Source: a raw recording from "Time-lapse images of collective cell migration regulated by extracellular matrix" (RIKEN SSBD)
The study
Human bronchial epithelial (NHBE) or MDCK cells were seeded sparsely or as stencil-shaped patches to test how extracellular matrix affects collective migration. Conditions across the collection include a printed fibronectin zone or none, a Matrigel cover or none, and Matrigel locally carved with magnetic beads before imaging.

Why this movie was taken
It is the Matrigel-covered condition for dispersed cells; a companion recording shows dispersed NHBE cells without the cover. Primary NHBE cells were seeded sparsely on a dish and covered with growth factor-reduced Matrigel, a basement-membrane gel, before imaging. Single-panel greyscale phase contrast, 40x objective, no fluorescent marker shown; 0.566 µm per pixel, field 362 x 272 µm. 323 frames, 5 min apart, from 0 to 26 h 50 min. Time 0 is the start of recording; the delay after seeding is unknown. No stimulus during recording is documented. File names include "DQ", possibly dye-quenched collagen, but whether this dish held any is unknown. Contrast is fixed (gamma 0.8). The gel itself is not labelled, and cells may cross the field edges. No clock or scale bar is visible in the two frames supplied.

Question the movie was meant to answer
How do sparsely seeded NHBE cells behave under a Matrigel cover, in shape, movement and contacts with one another, over about 27 h?

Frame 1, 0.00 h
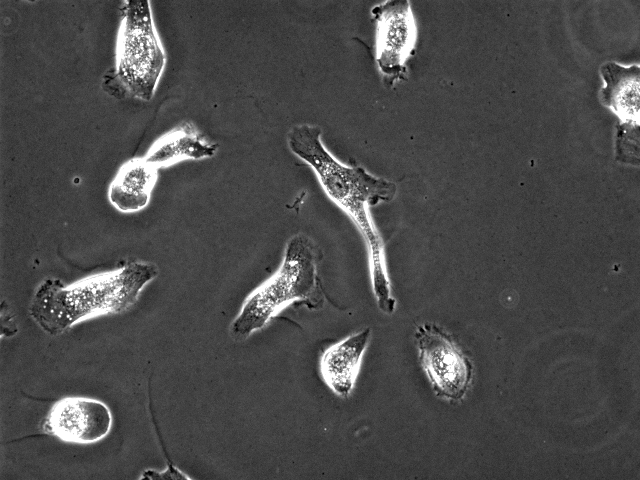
Primary human bronchial epithelial cells, which resemble the airway's basal progenitors, are sandwiched here between a dish and a basement-membrane gel rich in laminin and collagen IV. In such cells, integrins grip the matrix, actin polymerisation pushes out thin lamellipodia, and myosin contraction pulls up the rear; where cells meet, cadherin junctions can hold them together. The experiment asks whether matrix overhead, which could engage integrins on the normally free surface, changes how scattered cells move and whether they assemble.

The cells are already attached and many are polarised, but they have not formed a sheet: about a dozen lie mostly apart, and only one pair clearly touches, either neighbours that met or recent daughters. Several carry thin, phase-dark lamellae at opposite ends of a thick, granule-filled body, so they may be pulling two ways. The central cell has spread lamellae at one end and on its flank while a long, narrow process stretches behind, probably a tail still adhering. The compact cell at lower left has a smooth, granule-free front opposite fine trailing strands, probably retraction fibres, which suggests it is travelling away from them. The bright edges indicate thick cell bodies, not flat spreading. Direction and speed cannot be judged from one frame.

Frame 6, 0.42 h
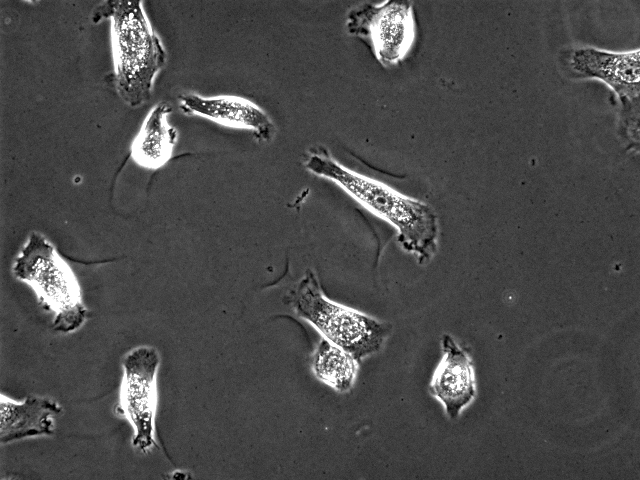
The cells are migrating quickly and repeatedly repolarising, while contacts form and break within minutes. The touching pair was not held by a lasting junction: their link thinned and parted by 0.17 h, but by 0.42 h both had protruded back towards each other. Meanwhile, the cell below centre pulled in its rear and travelled roughly 40 µm in 15 min to meet the compact cell beside it. They still touch, yet its new protrusion points away from the contact, possibly through local Rac suppression there.

The central cell's tail released within five minutes, supporting the earlier reading; myosin contraction probably outpulled its adhesions, and a broad lamella then formed at the end nearest the vacated tail. The lower-left cell advanced as predicted, then turned sharply.

Some fine curves I called retraction fibres may instead be gel edges: behind the lower cell of the pair, one traces its former outline, suggesting a vacated pocket.

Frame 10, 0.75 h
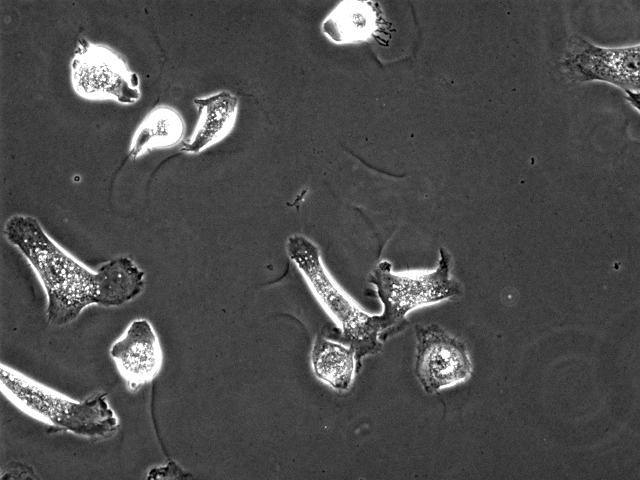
The cells are migrating in a stretch-and-release cycle, switching from elongated to compact within minutes. The central cell stretched to roughly 100 µm by 0.50 h, then its rear let go and it shortened to about 40 µm within five minutes, probably as myosin tension broke its rear adhesions. It then spread again and touched the neighbour below, which had nearly detached from the compact cell and now contacts both, an early cluster at most. The upper-left cell also rounded up but quickly formed a new front, arguing for contraction rather than mitosis.

The upper pair rejoined by 0.50 h and separated by 0.67 h, so any cadherin adhesion was too weak to hold them. The rounder cell then reversed towards its old track.

The fine curves stay in place after cells leave, and the retracting topmost cell left an angular outline, strengthening the vacated gel-pocket reading; deposited residue remains possible. Its dark branched strands look more like true retraction fibres. The reversing cell now points along one pocket edge, possibly guided by it.

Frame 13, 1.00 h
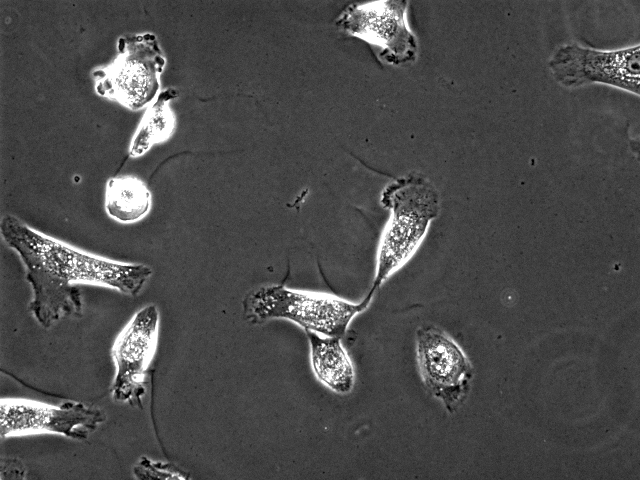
The cells are re-aiming their fronts away from the neighbours they touched, so contact is dispersing them more than assembling them. The central cell built a new lamella opposite its contact, and its leading edge advanced about 40 µm. The neighbour turned its own front the other way, stretching their contact into a thin tether by 1.00 h. This looks like contact inhibition of locomotion, although residual adhesion still holds. The compact cell remains attached to the neighbour.

The upper pair separated again. Its rounder member followed its curved track, then became nearly spherical by 1.00 h; contraction or early mitosis are both possible. Its former partner moved toward the upper-left cell, touched it by 0.92 h and left two lines bounding its vacated path, which fits a channel in the gel. The topmost cell respread into the outline it had left, suggesting pockets can be reused. I said these curves stay in place, but the one near the pair shifted and lengthened, so passing cells probably remodel them.

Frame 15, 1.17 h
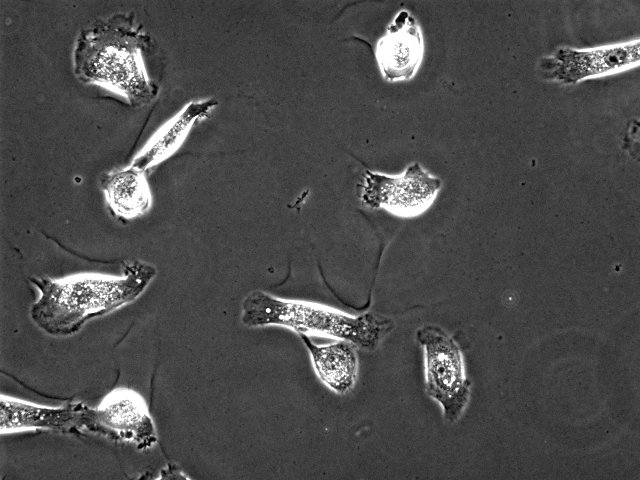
The cells keep cycling between stretching, rear release and respreading, and contacts neither stop this nor last. The central cell's tether held through 1.08 h. By 1.17 h its rear had sprung up into a compact body, leaving a fine strand along the tether's path (retraction fibre or gel crease). The neighbour had already begun a lamella at the tethered end and now spreads at both ends, though it still holds the compact cell.

At lower left, a cell pushed its front toward the elongated cell beside it, then pulled its rear in by about 40 µm within five minutes as they met. Fine lines flank its vacated place, again fitting a gel pocket.

In the upper group, the slender cell has left the upper-left cell, which spreads away from it, and now touches the round one. The round cell is flattening and extending small protrusions without dividing, so mitosis now looks unlikely. The topmost cell also rounded by 1.08 h and is already protruding again, probably another contraction.

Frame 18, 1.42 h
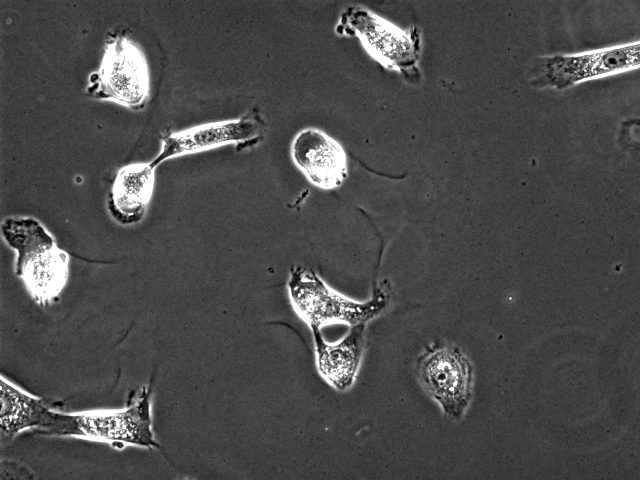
The cells keep migrating by stretch and release, but one contact is now outlasting the cycle. The neighbour and compact cell have stayed joined for about an hour and now touch by two arms around an open gap. Even when the neighbour's far end retracted after 1.33 h, both links held, so my remark that contacts do not last was too general. Cadherin adhesion may be strengthening here, though no junction is visible.

The central cell spread a new front away from its old tether, pulled in its rear by 1.33 h and moved roughly 50 µm in 15 min. The strand behind it stayed in place without following, favouring a gel crease or residue over a taut retraction fibre. The left-hand cell likewise lost its rear hold between 1.25 and 1.33 h and built a front upward, leaving a line along its former edge.

The slender and round cells now extend fronts in opposite directions, thinning their contact to a tether, again resembling contact inhibition. The lower-left cell respread away from its partner without detaching.

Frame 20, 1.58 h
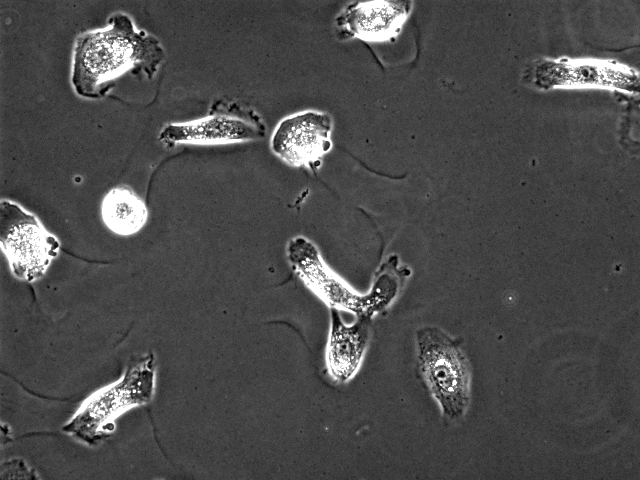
Contractile recoil is again breaking contacts while one adhesion persists and tightens. The slender and round cells' tether was gone by 1.50 h, and the round cell became nearly spherical and has not respread. Contraction is still likely after its earlier reversible rounding, but I dismissed mitosis too firmly; no division is visible. The curved line between them is slack, favouring a gel crease or residue over a membrane strand under tension. At lower left, the elongated partner let go after 1.50 h and withdrew beyond the field, leaving two lines around its vacated path.

By contrast, the neighbour and compact cell remain joined by both arms as the gap between them shrinks, perhaps through contact zippering or simply broadening arms. The neighbour still pulls two ways, with fronts at both upper ends.

The upper-left cell respread broadly, and it and the topmost cell each left a rounded outline behind, consistent with gel pockets. The left-hand cell advances behind a smooth front, with rounded, bleb-like bulges at its rear suggesting high contractility. The central cell has nearly reached the slender cell's ruffling end.

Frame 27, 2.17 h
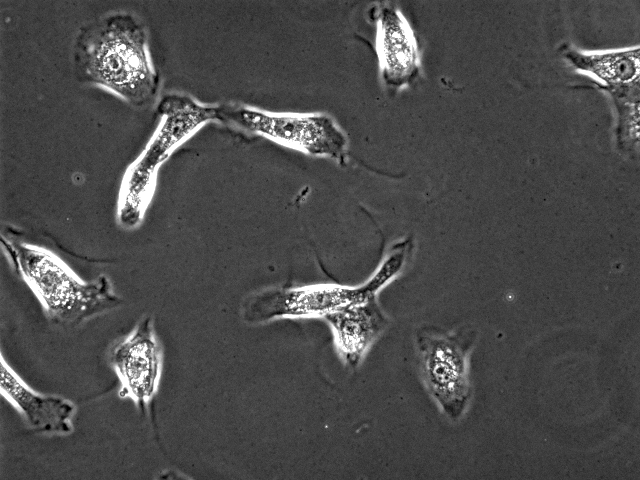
The round cell has rejoined its neighbours without dividing. It bulged at its margin by 1.75 h, met the slender cell by 2.00 h and had elongated against it by 2.17 h, so its rounding was probably prolonged contraction. The central cell touched the slender cell's other end and protruded away, yet the contact held, leaving a three-cell chain that now abuts the upper-left cell.

I read the left-hand cell's bulges as a contractile rear, but that end became its new front, spreading a fan-shaped lamella by 1.83 h. Similar bulges preceded the round cell's respreading, so they may be blebs or ruffles where protrusion restarts.

The neighbour and compact cell closed their gap by 1.75 h and now share a broader contact, consistent with strengthening adhesion. The neighbour's swinging arm left a line along its former edge. The lower-left cell stretched, then shortened from about 75 to 45 µm within five minutes. Beside it, a cell, perhaps the departed partner, re-entered along the vacated path, supporting channel reuse.

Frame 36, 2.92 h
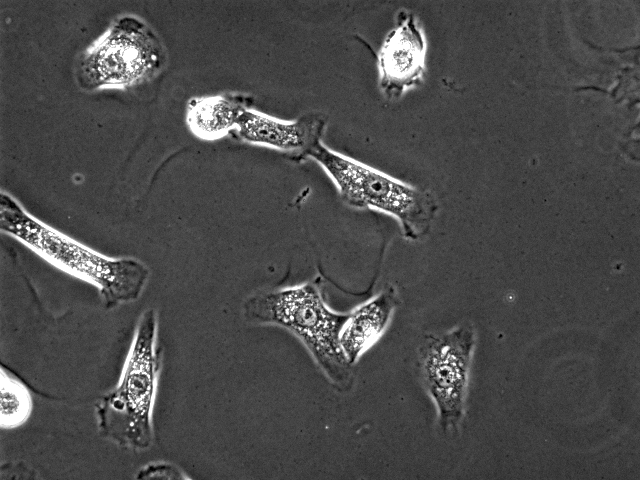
The cells are starting to persist as small groups, not because every contact holds but because broken ones quickly re-form. In the upper chain, the central cell's contact, which I described as holding, thinned to a tether at 2.42 h and had parted by 2.50 h. The slender cell then spread a lamella into the gap, the central cell stretched back, and they touched again by 2.67 h. The central cell now protrudes at the far end while the round cell has pulled in its rear and rounded up, still attached. Nested curves flank its vacated path, again fitting a gel pocket.

The neighbour's long arm has withdrawn, and it spreads broadly with the compact cell tucked against it along a curved border. After about 2.5 h together, this is the strongest case for stable adhesion.

The left-hand cell withdrew its front by about 30 µm, then re-extended along nearly the same path within ten minutes, consistent with a pre-opened channel. The lower-left partner has stayed round since 2.67 h; mitosis is possible, but no division is visible.

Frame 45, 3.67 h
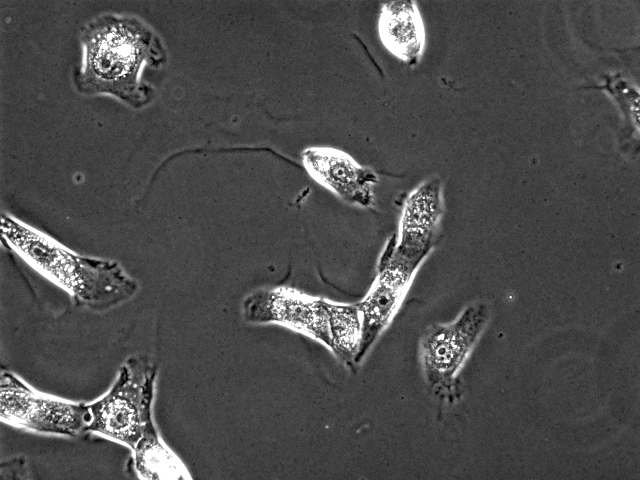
The cells are trading partners as they assemble: weaker contacts break under traction while a larger group gains members. The central cell left the slender cell by 3.17 h and moved toward the compact cell along the curved line already joining their positions, which fits guidance by a gel crease or channel. It rounded and blebbed on contact by 3.33 h, then spread by 3.50 h, again placing blebbing just before respreading.

The slender cell's front reached it by 3.50 h while its tether to the round cell thinned; by 3.67 h that tether had broken, leaving a four-cell chain. The round cell's tail also released, shortening it from about 90 to 45 µm, and a line remains where the tail lay.

The neighbour and compact cell kept their border throughout, so cadherin adhesion probably resists pulling there. At lower left, the partner stayed a smooth sphere for about 35 min, then gave way within five minutes to a distinctly smaller sphere, about 21 µm high instead of 28, at 3.33 h, which elongated by 3.50 h. That step is what one daughter of a division would look like, with its sister beyond the field edge, but the split itself is not visible. The lower-left cell now bridges this cell and a third one.

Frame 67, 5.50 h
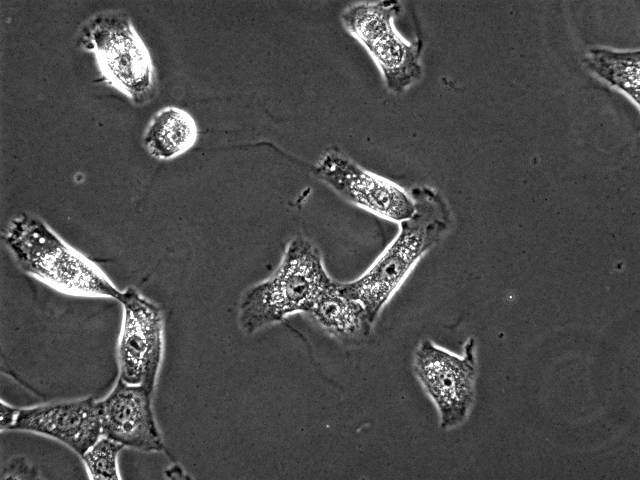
The cells are building two multicellular strands while still shedding members, and one cell has divided. The topmost cell was a sphere of about 27 µm from 4.00 to 4.25 h, elongated at 4.33 h and cleaved into two equal lobes by 4.42 h, so mitotic rounding to furrowing took about half an hour. By 5.00 h two bodies, each with a granular centre, were parted by a deep cleft; at 5.50 h they lie packed within one outline again. This separates true mitosis from the blebbing, reversible roundings seen earlier.

The round cell rejoined the chain, briefly making five. One end cell then stretched along the old curved track, broke away after 4.92 h and moved roughly 100 µm in about half an hour, rounding near the track's far end. Another now extends onto the same route while keeping its contact, strengthening the case for a reusable gel path. The neighbour, compact and central cells remain joined, so adhesion at the core probably outlasts traction at the tip.

At lower left, cells flattened into a branched cluster. The left-hand cell joined it by 4.58 h; its contact has survived repeated repolarisation but is now narrow as its front points away.

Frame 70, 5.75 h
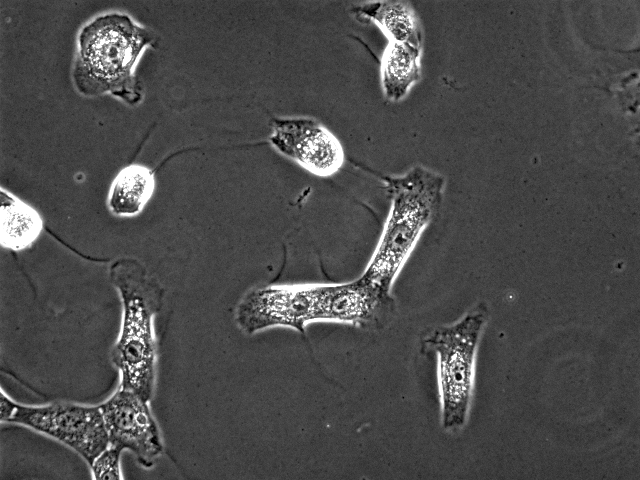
The two strands keep their cores but lose their tips, because traction breaks the narrow end contacts while broader borders hold. The left-hand cell's contact gave way after 5.58 h and the cell recoiled into a compact body. The upper chain's tip cell followed after 5.67 h, pulling in its rear by about 30 µm within five minutes as its front advanced along the old track. Each left a fine line to its former partner; the left-hand line is curved, favouring a gel crease or residue over a taut membrane strand. Both partners now have lamellae at the vacated contact, and the left-hand one's began before the break.

The earlier escapee has turned off the old track and moved about 40 µm, and lines lengthen behind it, so it probably opens new paths as well as reusing old ones. The neighbour withdrew an arm, leaving two flanking lines, yet kept its border with the compact cell.

The topmost daughters again show a deep cleft with a nucleus on each side, as expected after completed cytokinesis.

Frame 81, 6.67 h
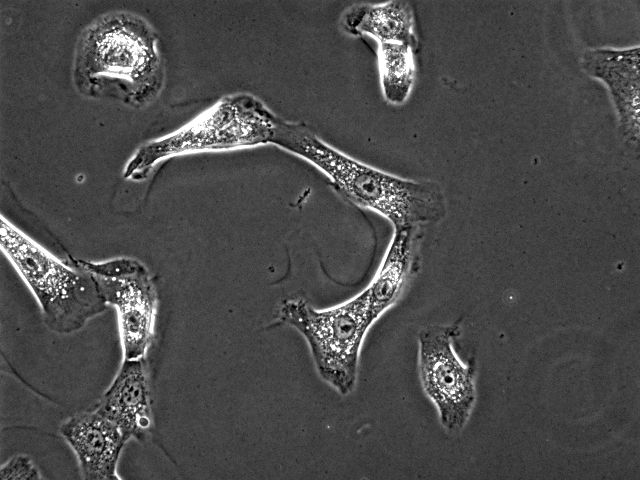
The two strands are rebuilding by re-using the routes along which they broke, so separation under the gel is often temporary. The escapee turned back by 6.08 h, leaving a U-shaped outline at the dead end of its new path, while the tip cell advanced toward it along the old track. They met by 6.17 h and packed into one compact mass with no clear border at first. The strand's end cell stretched after them, its front bubbled with bleb-like bulges, then smoothed into a lamella that reached the mass by 6.50 h. This leaves a chain of probably five, although the merged part does not clearly show two nuclei.

The left-hand cell likewise retraced its line and rejoined its former partner by 6.50 h, supporting gel guidance. That cluster meanwhile lost its leftward arm after 6.33 h, leaving a line.

The topmost daughters narrowed to a thin waist twice yet stayed joined, and now share a straight border, so the sisters hold together where many unrelated contacts have parted.

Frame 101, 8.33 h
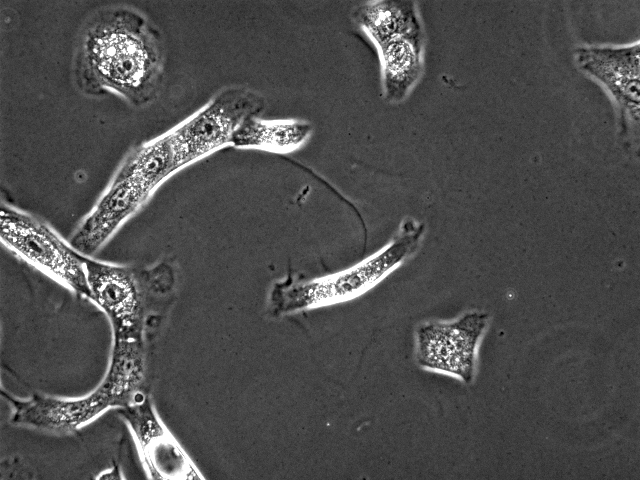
The upper strand has split inside its core, while its other end has moved on to meet the lower-left cluster. The last two cells pulled apart from about 7.50 h, their contact thinning to a tether at 7.75 h as the end cell protruded away. It broke by 8.08 h, so I overstated the durability of core adhesion. The end cell then repolarised and elongated alone, and its former partner recoiled toward the strand, probably by myosin contraction. The slack curve left behind favours a gel crease or residue over a taut membrane.

The remaining cells lined up in a smooth-sided column whose leading end advanced about 50 µm to touch the cluster by 8.33 h. Three nuclei now show in the column, which supports two cells in the earlier merged mass.

The cluster's narrow neck at 6.92 h broadened instead of breaking. Its lower cells linked with one arriving from the left, and a bulky newcomer now abuts from below. Its large, smooth oval could be a vacuole or a rounded body.

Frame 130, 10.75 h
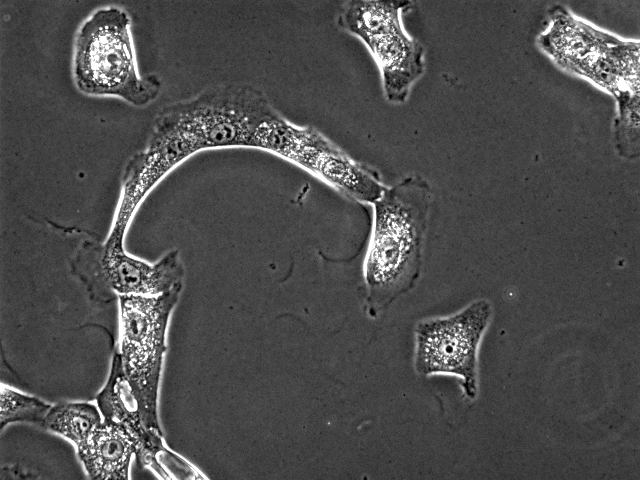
The strand has rejoined the cell it lost, by growing its end back along the route of the break, and one of its cells has divided on the way. The curved line stayed in place for over two hours and ended in a free hook once the lone cell moved off, strong evidence for a gel crease or residue rather than a stretched membrane. From 9.50 h the strand's end cell extended along it, others followed, and they touched the lone cell between 10.33 and 10.75 h. That cell had not migrated steadily but shuttled between two positions, then spread broadly by 10.75 h.

One strand cell rounded at 8.50 h, lengthened along the strand by 8.92 h and became two compact bodies with a border between them by 9.17 h, while a neighbour's nucleus slid past. Five nuclei can then be followed where four had been: four along the strand, and one that moved down into the junction with the cluster. The strand's smooth concave edge now follows the old line while lamellae spread on the convex side; gel confinement or an actin cable could hold that edge.

The other end stayed joined to the cluster, making one arch. The cluster's upper left arm withdrew, while the bulky newcomer left by 8.75 h and returned along its vacated path.

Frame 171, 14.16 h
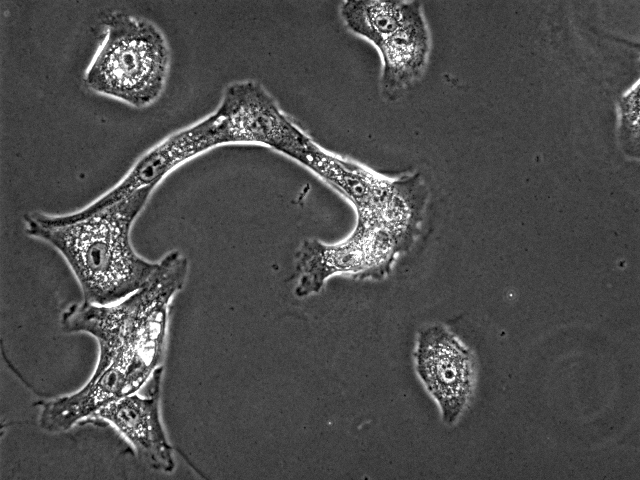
The arch is breaking and rebuilding along its own path, so the route in the gel lasts longer than the contacts on it. By 11.33 h most strand cells had shifted toward the formerly lone cell, stretching the opposite limb into a tether. That limb's cell detached from the lower cluster by 11.92 h despite its broad, straight border. The arch itself broke by 12.50 h as cells packed together at the far end, leaving one compact cell at the crown.

A curved line remained exactly where the concave edge had been. The packed group sent an arm along it by 13.00 h and the arch was whole again by 13.58 h, so a gel boundary now explains that edge better than an actin cable.

One packed cell was bright and round at 13.58 h but had respread by 14.16 h. Crown plus group still show about five nuclei, favouring contraction over division. The lower cluster rejoined the arch but lost its leftward and bulky partners, leaving lines, while the upper-left cell mostly reoriented in place.

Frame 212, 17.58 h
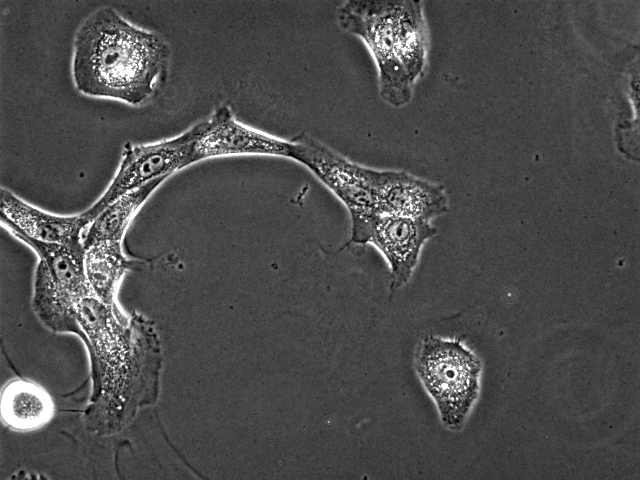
The arch is now acting as a track for cell exchange: it stays joined while strand cells shift along it toward the left-hand cluster. The left limb's nucleus slid to its base by 15.33 h, a leftward arm formed there by 15.83 h, and another nucleus entered the junction by 16.41 h. The concave edge hardly moved, again fitting a gel boundary, while lamellae grew and shrank on the crown's convex side. The opposite end probed downward by 14.75 h, then pulled back, probably by myosin contraction.

The cluster still trades members. The vacuole-filled cell and its neighbour moved down together, and the vacuolated one was gone by 16.41 h. The remaining cells lengthened downward, and many bright clefts between them narrowed by 17.58 h, suggesting closer contact.

A cell extended to the cluster's foot at 17.00 h; by 17.58 h a sphere, probably the same cell, sits there with straight, fine strands to the cluster, probably retraction fibres. Mitotic rounding is likely, but contraction or death remains possible; no division is visible.

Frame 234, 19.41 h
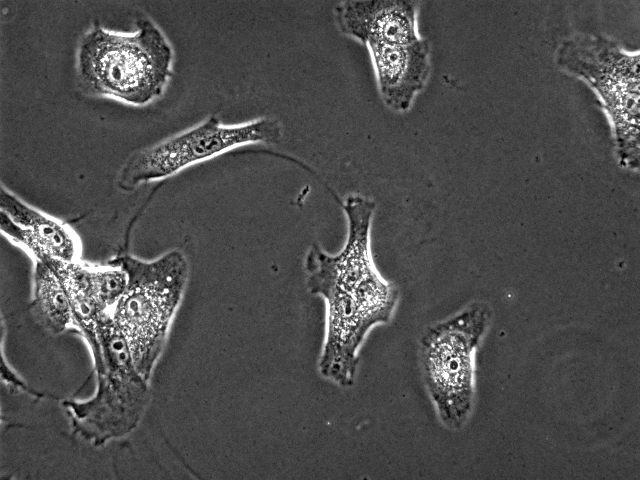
The arch has come apart at both ends, leaving its crown cell alone while the route in the gel persists. That cell's left contact thinned to a tether by 18.16 h. It let go on the right by 18.50 h and recoiled against the left limb, probably by myosin contraction. It then stretched back towards the right, partly along the old curve, but left the limb after 19.08 h. Curved lines now remain on both sides, and the right-hand group has extended an arm to the end of one, as before earlier reunions.

In the cluster, cells are exchanging neighbours: nuclei have changed places, one now near the foot, and the top edge has rounded up where the crown cell left. Bright gaps reopened between them, so the closer contact I suggested did not last.

The sphere divided. It became two-lobed at 17.67 h, and by 17.75 h one body was already flattening beside a still-bright one; by 18.25 h two bodies with a cleft between them were visible. The flatter daughter led with a broad lamella, reached the cluster's foot by 18.50 h, then withdrew beyond the field.

